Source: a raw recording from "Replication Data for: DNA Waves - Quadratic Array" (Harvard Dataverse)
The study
Cell-free polymer physics. Solutions of purified, stained DNA are driven by pressure through a microfluidic channel holding a square array of fixed micropillars (pitch about 18 µm). DNA length (1 to about 166 kbp), concentration, buffer and pressure vary between recordings, to see how the DNA solution behaves as it flows. Nothing is alive or enzymatically active.

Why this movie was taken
It is one condition of that series: 1 kbp DNA, 422 ng/µL, 5x TE with beta-mercaptoethanol (inferred 3%), nominal 100 mbar; when pressure was switched on or off is unknown. Single-panel widefield fluorescence, 10x, mid-array (inferred). Grey is DNA-bound dye (YOYO-1 per the paper); brightness roughly follows local DNA amount and illumination. Pillars and walls are dark; the dark lattice is not cells. About 1.60 µm per pixel (inferred). 225 frames, 42.1 ms apart, from 25.26 to 34.69 s of a 60 s recording; pairs of raw frames averaged, exposure 19 ms each. Contrast is fixed within this movie (gamma 0.8) and not comparable with others. Single molecules are not resolved, flow direction is not recorded, and fluid can pass several pillars between frames. Not selected for its content; it may be uneventful.

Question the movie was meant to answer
At this DNA length and pressure, how is fluorescence distributed between the pillars, and does it change in space or time?

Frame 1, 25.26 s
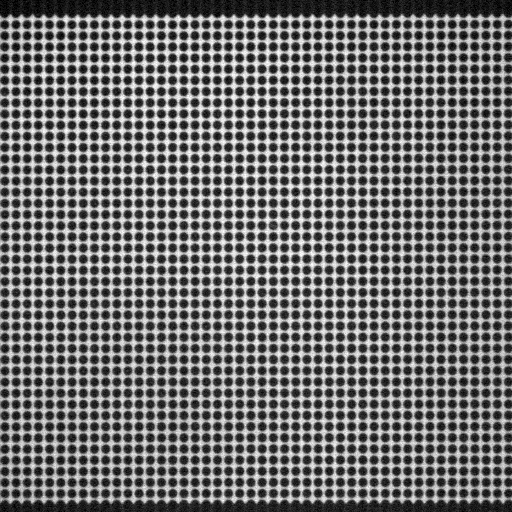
The system is a solution of short DNA duplexes pushed by pressure through a square forest of fixed pillars between two side walls. Each 1 kbp molecule is about 0.34 µm long, only some seven persistence lengths, so it should form a loose coil well under a micrometre across, far smaller than the gaps between pillars. By a rough estimate, 422 ng/µL lies near or below the concentration at which such coils overlap, and a deformed coil should relax in about a millisecond or less. Much longer DNA at similar concentrations overlaps strongly, stretches around obstacles and stores elastic stress, which can make the flow and local concentration uneven. This recording probes whether short DNA does anything similar or simply travels with the fluid.

At present the DNA fills the spaces between pillars almost evenly: the YOYO-1 signal is continuous from wall to wall, and the close-up shows no bands, depleted wakes or accumulations beside particular pillars. The fine speckle looks like camera noise, and the slight broad shading may be illumination. This fits a well-mixed, weakly interacting solution. However, a uniformly stained fluid looks the same at rest or in motion, so one frame cannot show whether it is flowing.

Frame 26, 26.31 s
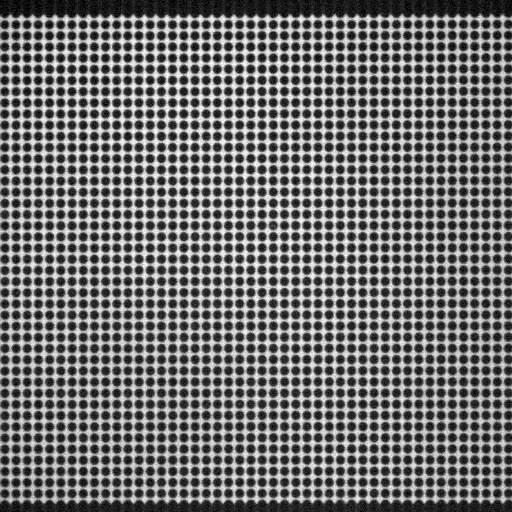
The DNA solution is flowing along the channel while its DNA stays evenly spread. From about 25.5 to 25.9 s one faint bright speck, probably a stained clump or particle, rides the fluid from one end of the field to the other. It advances about 80 µm, four to five pillars, per frame, nearly 2 mm/s, and keeps to a single lane between two pillar rows. Only this speck reveals the motion: the YOYO-1 signal of the dissolved DNA shows no band, wake or dense patch forming or travelling, and its overall level holds.

Flow outruns diffusion here. DNA of this length probably diffuses at 3 to 6 µm²/s, so a molecule wanders only 2 to 3 µm in the roughly 0.4 s it takes to cross the field. Diffusion can therefore blur irregularities within a pore, but it should hardly mix one lane with the next. The missing broad patterns suggest that the DNA is not collectively building up concentration differences, rather than that diffusion erases them.

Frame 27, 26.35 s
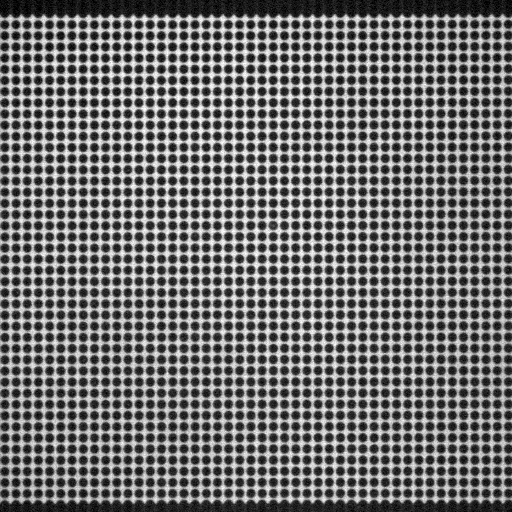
The DNA solution does not visibly change over this single 42 ms step. The YOYO-1 signal still fills the gaps evenly from wall to wall, and even where the two frames differ most, the difference is only fine grain with no coherent shape or shift.

The short interval adds one constraint. At the diffusion rate estimated earlier, a molecule wanders only about a micrometre in this time, so diffusion could not have erased a pore-sized dense or depleted patch between the frames. Flow could still have carried such a patch several pillars along, but none appears elsewhere in the array. The solution therefore seems evenly mixed at each moment, rather than patchy and smoothed between exposures, though faint patches below the noise, or ones blurred by fast flow during an exposure, would escape detection.

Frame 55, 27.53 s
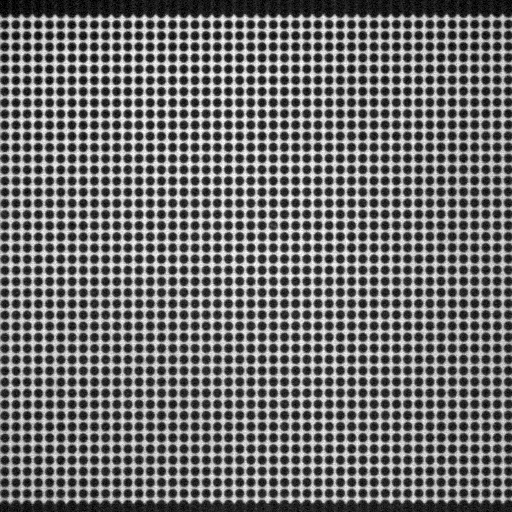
The DNA solution stays evenly mixed for another 1.2 s: the YOYO-1 signal between pillars keeps the same level and distribution from wall to wall. A second, much fainter speck possibly passes along another lane between about 26.5 and 27.0 s at a similar speed to the first, which would mean the flow continues, but it barely rises above the noise.

The pillar surfaces add a little information. If DNA were sticking to them or being trapped in slow-moving fluid beside them, bright rims or one-sided deposits should build up as flow brings more DNA; none grows here. That is plausible for short, negatively charged duplexes, which would probably be weakly repelled if the walls are also negative and have little length with which to hook around a post. A thin adsorbed layer would be below this resolution, though.

One pillar near mid-array is clearly less dark than its neighbours. Because it stays put, it is more likely a pillar defect or stuck stained material than a DNA patch carried by the fluid.

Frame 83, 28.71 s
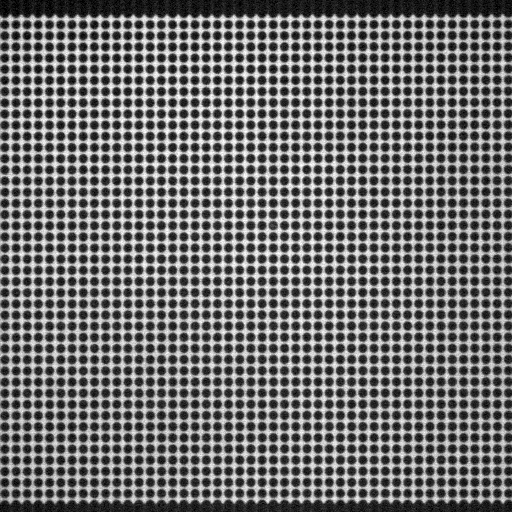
The DNA solution remains evenly mixed, with no dense or depleted region forming or travelling through the pillar forest during this 1.2 s. YOYO-1 brightness between the pillars holds steady from wall to wall. A faint dimming across several pillar columns stays in place, so it is more likely uneven illumination than DNA carried by flow. The less-dark pillar near mid-array also persists unchanged, which supports a fixed defect or stuck material.

This uniformity has now lasted about 3.5 s, and the mechanics of short DNA offer a likely reason. At nearly 2 mm/s, the speed of the speck seen at 25.5 s, fluid passes a pillar about every 9 ms, whereas a coil should recoil in well under a millisecond. Squeezing into and out of a neck then stretches it at perhaps a few hundred per second, when several thousand would be needed to hold it extended. Shear beside the pillar surfaces may be faster, a few thousand per second. The coils should therefore store little elastic stress to drive concentration waves.

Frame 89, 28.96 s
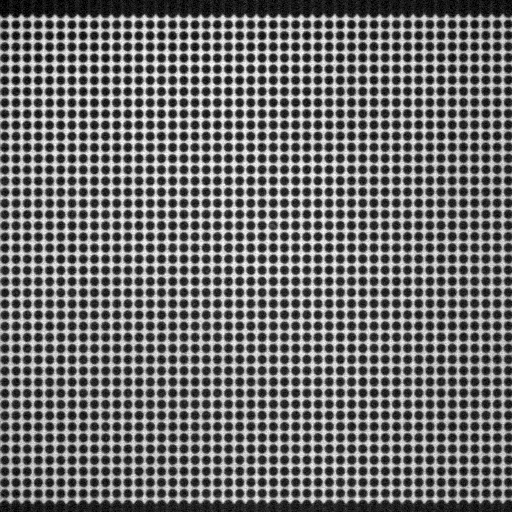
The DNA solution holds its even distribution through this quarter second. YOYO-1 brightness between the pillars shows no travelling band, wake or deposit, only grain that differs from frame to frame, and the less-dark pillar stays as it was.

Counting molecules helps explain that grain. At 422 ng/µL, 1 kbp DNA amounts to roughly 400 molecules per cubic micrometre, so even a 1 µm deep slice under one pixel would hold about a thousand. Random variation in that number would be only about 3%, and smaller through a deeper channel, whereas the grain is about 6% per pixel. The speckle is therefore probably mostly camera and photon noise rather than DNA clustering.

The same estimate puts neighbouring molecules some 0.14 µm apart, about one diameter of a 0.12 µm coil, so the solution is crowded but still below overlap. The coils should entangle little, leaving no network to tear or bunch around the pillars as the fluid carries them past.

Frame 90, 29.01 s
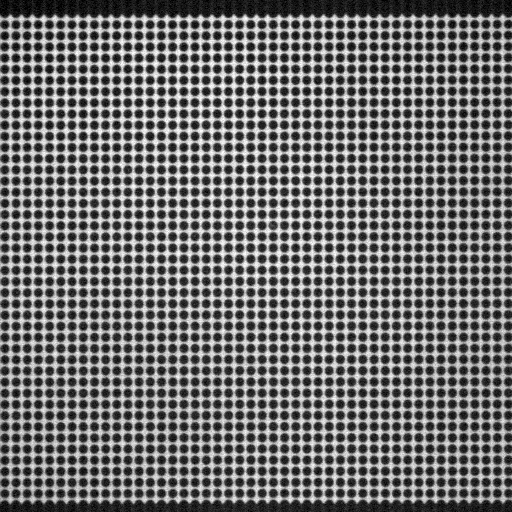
The DNA solution does not visibly change over this 42 ms step. YOYO-1 brightness between the pillars keeps the same level and evenness from wall to wall, and even the region that differs most shows only reshuffled grain, with no patch that appears, vanishes or shifts. The less-dark pillar near mid-array looks slightly fainter, but by no more than the noise, so I would not read it as material detaching.

Another reason for this evenness is that flow around pillars only rearranges what it carries. A uniform solution of an incompressible fluid stays uniform however its streamlines split and rejoin, unless the DNA itself drifts across them, sticks, or separates into dense and dilute regions. Coils this small compared with the gaps probably do little of that here. The steady signal fits DNA acting as a passive passenger of the flow that the speck at 25.5 s revealed, although no tracer shows the motion in this step itself.

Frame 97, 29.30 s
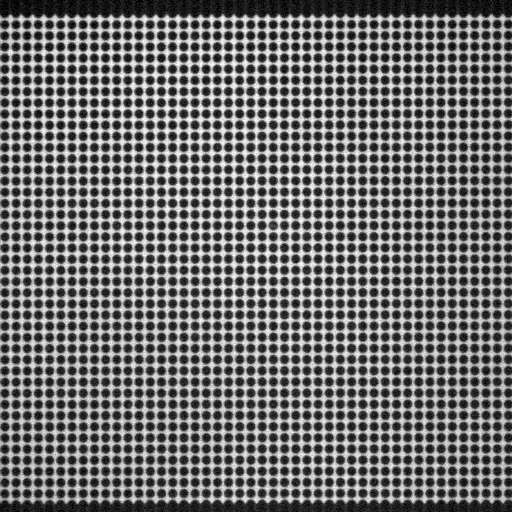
The DNA solution stays evenly mixed across this 0.3 s. YOYO-1 brightness between the pillars keeps its level and distribution from wall to wall, and no dense or depleted patch passes through or lingers, even in the area that differs most. The less-dark pillar near mid-array keeps the brightness it had at 29.01 s, within the noise, so nothing suggests that material is detaching.

The buffer probably favours this evenness too. In 5x TE, salt should screen the DNA's charge beyond roughly a nanometre or two, but the duplexes still repel each other at close range. EDTA also binds the divalent metals that could help bridge or aggregate them. The molecules therefore have little reason to clump or separate into dense and dilute regions. That fits the steady signal but is not tested here. The lone speck at 25.5 s shows at most that a rare clump or particle can be present.

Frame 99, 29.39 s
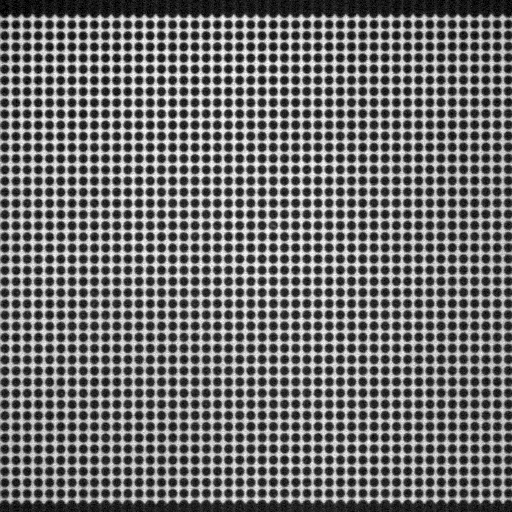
The DNA solution does not visibly change over this 85 ms. YOYO-1 brightness between the pillars keeps the same level from wall to wall, the area that differs most shows only grain, and both the fixed broad shading and the less-dark pillar near mid-array persist. No dense or depleted region forms or passes through, although at the speed of the speck seen at 25.5 s the fluid would have moved on by about nine pillars.

At this concentration neighbouring coils sit nearly one diameter apart, so they probably brush against each other often. Chains this short should nonetheless slip past one another rather than entangle, so crowding alone need not make the solution patchy, consistent with the even signal here.

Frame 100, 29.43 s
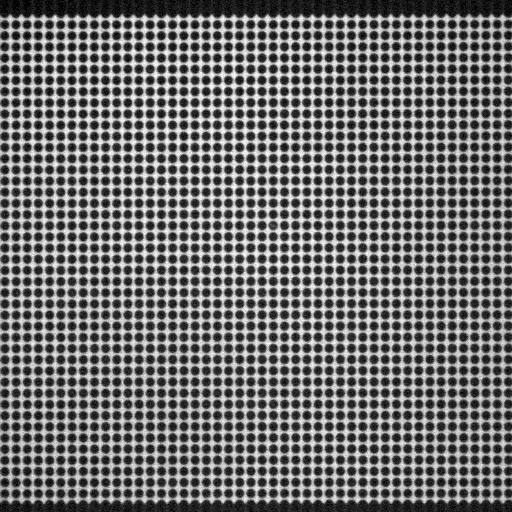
The DNA solution does not visibly change over this 42 ms step. YOYO-1 brightness between the pillars stays level from wall to wall, the region that differs most shows only reshuffled grain, and the less-dark pillar near mid-array remains in place.

The evenness speaks to how much DNA is present, not to its shape. YOYO-1 brightness roughly follows the amount of DNA in each spot, so coils could be briefly stretched or aligned as they squeeze between pillars and the signal would look almost the same, provided they did not bunch together or drift across the flow. The steady signal therefore argues against DNA gathering into dense and depleted regions large and strong enough to resolve, but it cannot show whether individual molecules are relaxed or deformed as the flow carries them.

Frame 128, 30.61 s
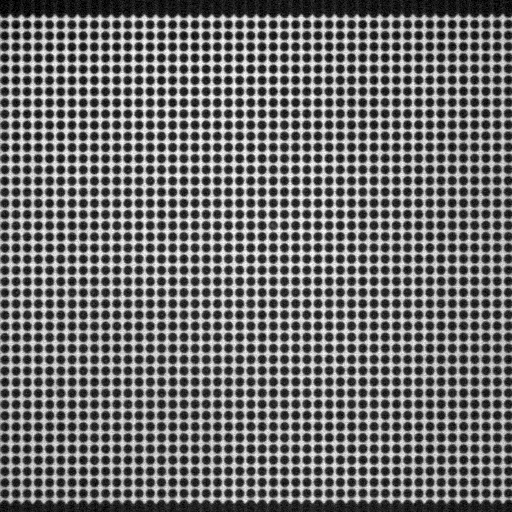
The DNA solution stays evenly mixed through another 1.2 s. YOYO-1 brightness between the pillars keeps its level from wall to wall, no dense or depleted band forms or passes through, and even the area that differs most shows only changing grain. The less-dark pillar near mid-array remains in place.

More than 5 s of lit recording now shows no visible dimming, and renewal by flow is probably a sufficient reason. At the nearly 2 mm/s of the speck seen at 25.5 s, a molecule spends only about 0.4 s in the field, so the DNA in view would be replaced many times and each molecule would receive little light. Beta-mercaptoethanol may help too: other YOYO-1 work adds 3% of it as an oxygen scavenger to suppress light-driven nicking of DNA (PMC3799460). Steady brightness cannot separate the two effects, nor would it reveal occasional strand breaks, because shorter fragments would still carry dye.

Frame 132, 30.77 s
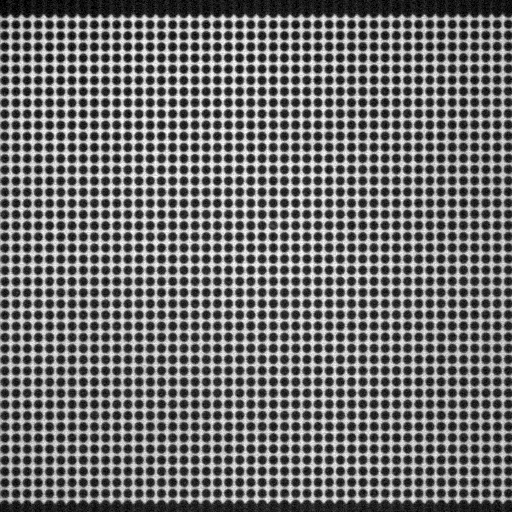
The DNA solution does not visibly change over this 0.16 s. YOYO-1 brightness between the pillars stays even from wall to wall at every step, with no dense or depleted patch growing, drifting or passing through. The less-dark pillar near mid-array flickers only with the grain and stays in place.

The relevant timescales limit what this steadiness can mean. A coil that relaxes in about a millisecond or less, as estimated earlier, could stretch and recoil as it passes each pillar, about every 9 ms, and any such cycling would be averaged away within the exposure. Density waves spanning many pillars, like those longer DNA forms in similar arrays, need stress or concentration differences that outlast the trip from one pillar to the next. None appears here. In those arrays, waves were not found when the DNA was shorter than the spacing between pillar rows (PMC10893274); at 0.34 µm against about 18 µm, this DNA is far shorter, so it probably lacks that lasting collective memory.

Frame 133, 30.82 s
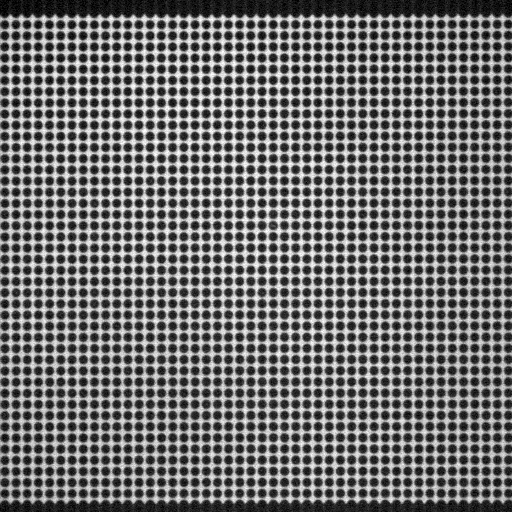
The DNA solution does not visibly change over this 42 ms step. YOYO-1 brightness between the pillars stays even from wall to wall, the area that differs most shows only grain, and the less-dark pillar near mid-array persists; the faint streak within it is no clearer than the noise allows.

The pattern within each pore adds a little. The signal is brighter in the open spaces between four pillars than in the narrow necks between two, probably because blur from the dark pillars dims the necks rather than because DNA collects in the openings. The necks through which the lanes run are about 6% dimmer than the sheltered necks between successive pillars in a row. Slightly tighter necks would explain that without any depletion. If flow were strongly piling DNA up on one side of every pillar, or trapping it in repeated wakes, the two sides of each pillar should differ clearly, and no bias beyond a few percent is evident. This fits DNA that follows the fluid passively.

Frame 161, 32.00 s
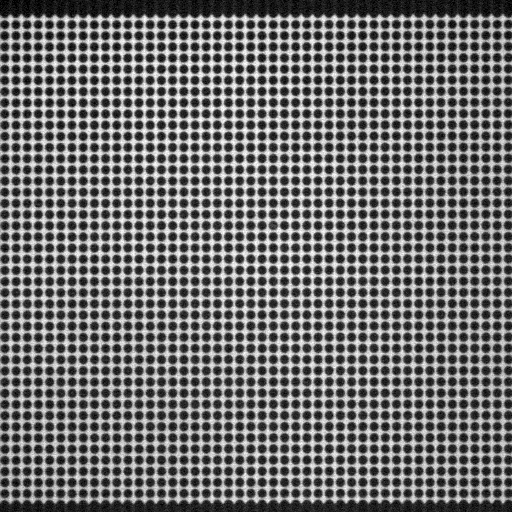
The DNA solution stays evenly mixed through another 1.2 s. YOYO-1 brightness in the pores keeps its level from wall to wall, no dense or depleted patch forms or travels, and even the area that differs most shows only changing grain. The less-dark pillar near mid-array stays in place, its contrast wavering with the noise.

The pillar surfaces should be well supplied with DNA. A molecule in the middle of a pore is about 6 µm from the nearest pillar, which diffusion alone would take roughly two to five seconds to cover. Flow helps by carrying molecules through necks only about 4 µm wide and by replacing the fluid. Incoming DNA would keep the pores bright even if some were sticking, so the telling sign is at the surface: pillar rims should brighten as DNA accumulates. None does over nearly 7 s. Short DNA thus seems to leave these surfaces freely, unless a thin layer had already saturated them before this recording segment began.

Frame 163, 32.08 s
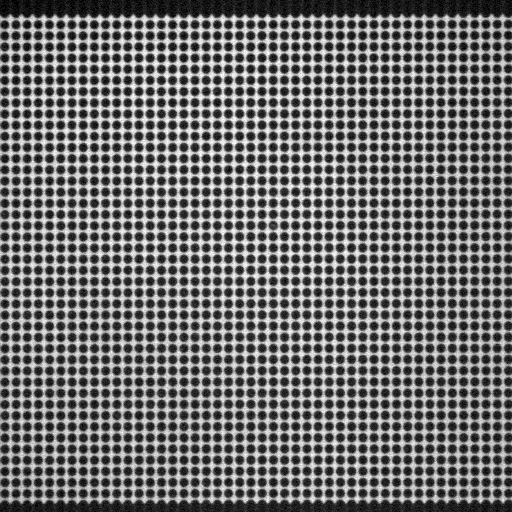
The DNA solution does not visibly change over this 85 ms. YOYO-1 brightness between the pillars stays level from wall to wall, the area that differs most shows only reshuffled grain, and the less-dark pillar near mid-array wavers within the noise without moving.

The DNA signal also continues right up to the side walls. In other polymer flows, coils can migrate away from walls and leave a depleted layer. Coils only about 0.12 µm across, carried by a flow that deforms them little, would probably make one too thin to resolve here. The frames therefore rule out broad depletion along the walls, at least down to the width of one lane between pillar rows, but not a thin layer.

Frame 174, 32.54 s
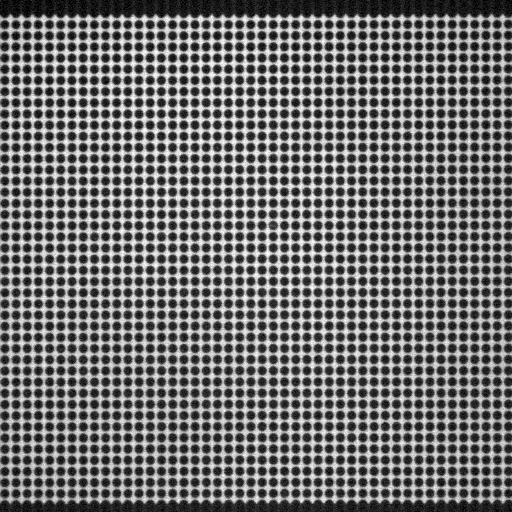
The DNA solution stays evenly mixed through this half second. YOYO-1 brightness between the pillars holds its level from wall to wall, and no dense or depleted patch grows, drifts or passes through. Even the area that differs most shows only changing grain. The less-dark pillar near mid-array keeps its contrast within the noise.

The dye itself qualifies the coil sizes in earlier notes. In other work, YOYO-1 slides between base pairs and lengthens fully saturated DNA by roughly a third (PMC3799460), so the 0.34 µm length is for bare DNA. The staining ratio is not given here; at the one dye per 50 base pairs used in a closely related study (PMC10893274), the lengthening would be only about 3%. Heavy staining could bring these coils closer to overlap, but they would still be far smaller than the gaps and too short to entangle much, so uniformity remains the likely outcome in this flow.

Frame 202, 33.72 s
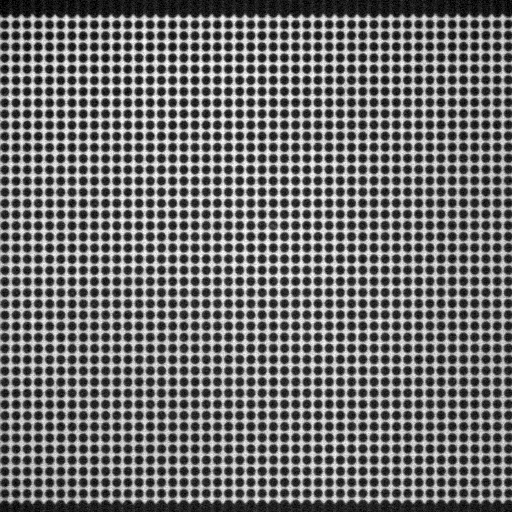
The DNA solution stays evenly mixed through another 1.2 s. YOYO-1 brightness between the pillars keeps its level from wall to wall, no dense or depleted patch forms, drifts or passes through, and even the area that differs most shows only changing grain. The less-dark pillar near mid-array keeps the contrast it had at 32.54 s.

Inertia is unlikely to stir this fluid. In gaps of about 4 µm, a water-like solution would need speeds around a few tenths of a metre per second before inertia rivalled viscosity. At the nearly 2 mm/s of the speck seen at 25.5 s, viscosity dominates about a hundredfold, so flow should stay orderly unless DNA elasticity disturbs it, and these short coils probably supply little. The speck agreed with this: it kept to one lane past some 45 pillars. The evenness itself is weaker evidence, because even irregular motion of a uniformly stained fluid would be invisible.

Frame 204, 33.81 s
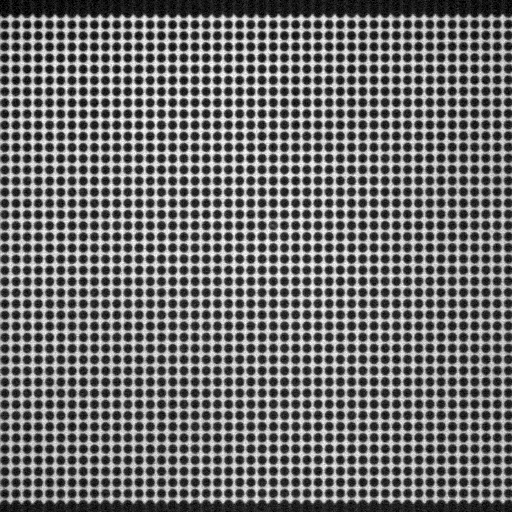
The DNA solution does not visibly change over this 85 ms. YOYO-1 brightness between the pillars stays level from wall to wall, no dense or depleted patch appears or passes through, and even the area that differs most shows only reshuffled grain. The less-dark pillar near mid-array remains in place.

The wandering of single molecules and the fading of dense patches are probably different at this crowding. Neighbours should slow each coil's own wandering somewhat, whereas their mutual repulsion makes a dense patch push outward, so concentration differences should fade at least as fast as the dilute rate suggests. That osmotic push resists bunching and would help keep the solution even as it flows, but no patch has appeared whose decay could test it.

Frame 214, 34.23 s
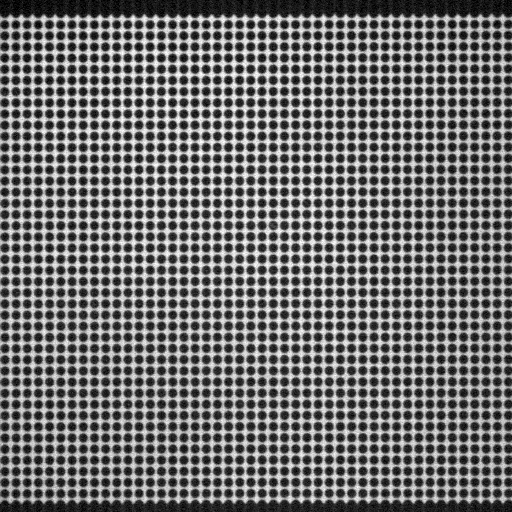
The DNA solution stays evenly mixed across this 0.4 s. YOYO-1 brightness between the pillars keeps its level from wall to wall, and no dense or depleted patch grows, drifts or passes through; even the area that differs most shows only changing grain. The less-dark pillar near mid-array stays in place and wavers within the noise.

At the nearly 2 mm/s of the speck seen at 25.5 s, this is about the time fluid takes to cross the whole field. A molecule, with a hydrodynamic radius of roughly 40 nm and diffusing at 3 to 6 µm²/s, would wander only 2 to 3 µm on the way, so diffusion alone would hardly erase a pore-sized patch before it left. That modestly strengthens the case that patches are not forming rather than forming and quickly fading. Faint ones drawn into streaks by the flow could still escape notice.

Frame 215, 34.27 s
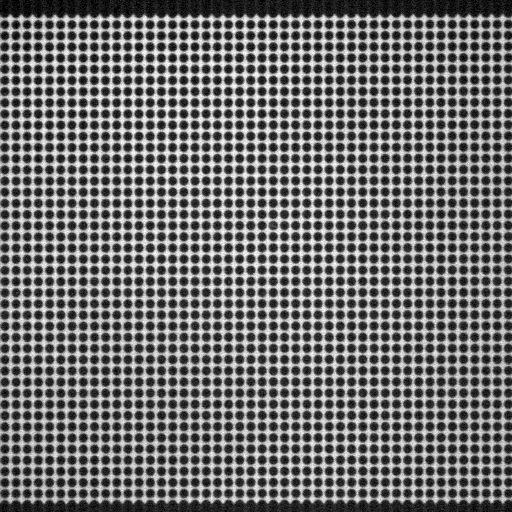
The DNA solution does not visibly change over this 42 ms step. YOYO-1 brightness between the pillars stays level from wall to wall, even the area that differs most shows only reshuffled grain, and the less-dark pillar near mid-array remains in place.

This evenness describes the DNA spread across the array, not through its depth. Widefield imaging at 10x largely adds up the signal from floor to roof, about 11 µm in closely related devices (PMC10893274), so DNA shifting toward mid-depth, or away from the floor and roof, would leave each pore about equally bright. Coils this small probably do little of that, but the frames cannot exclude it.

No pillar rim has brightened here either, so surfaces continually met by fresh DNA still show no sign of lasting attachment.

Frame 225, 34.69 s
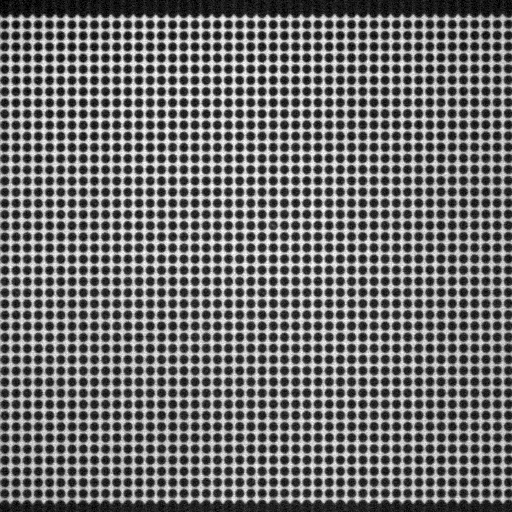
The DNA solution stays evenly mixed through this last 0.4 s. YOYO-1 brightness between the pillars keeps its level from wall to wall, no dense or depleted patch grows, drifts or passes through, and even the area that differs most shows only reshuffled grain. The less-dark pillar near mid-array is still in place, which fits a fixed defect or stuck material.

Over the 9.4 s followed here, then, dissolved 1 kbp DNA shows no resolvable change in its distribution, although a speck crossing near the start shows the fluid flowing at nearly 2 mm/s. The likely reason is that these coils are small, barely entangled and quick to recoil. For a coil this size in water-like buffer, a few tenths of a millisecond or less is likely, so flow would need to deform it at several thousand per second or faster to keep it stretched, and only shear beside the pillars may come near that. No speck marks the motion in these last frames, so flow is probably, not visibly, still running.

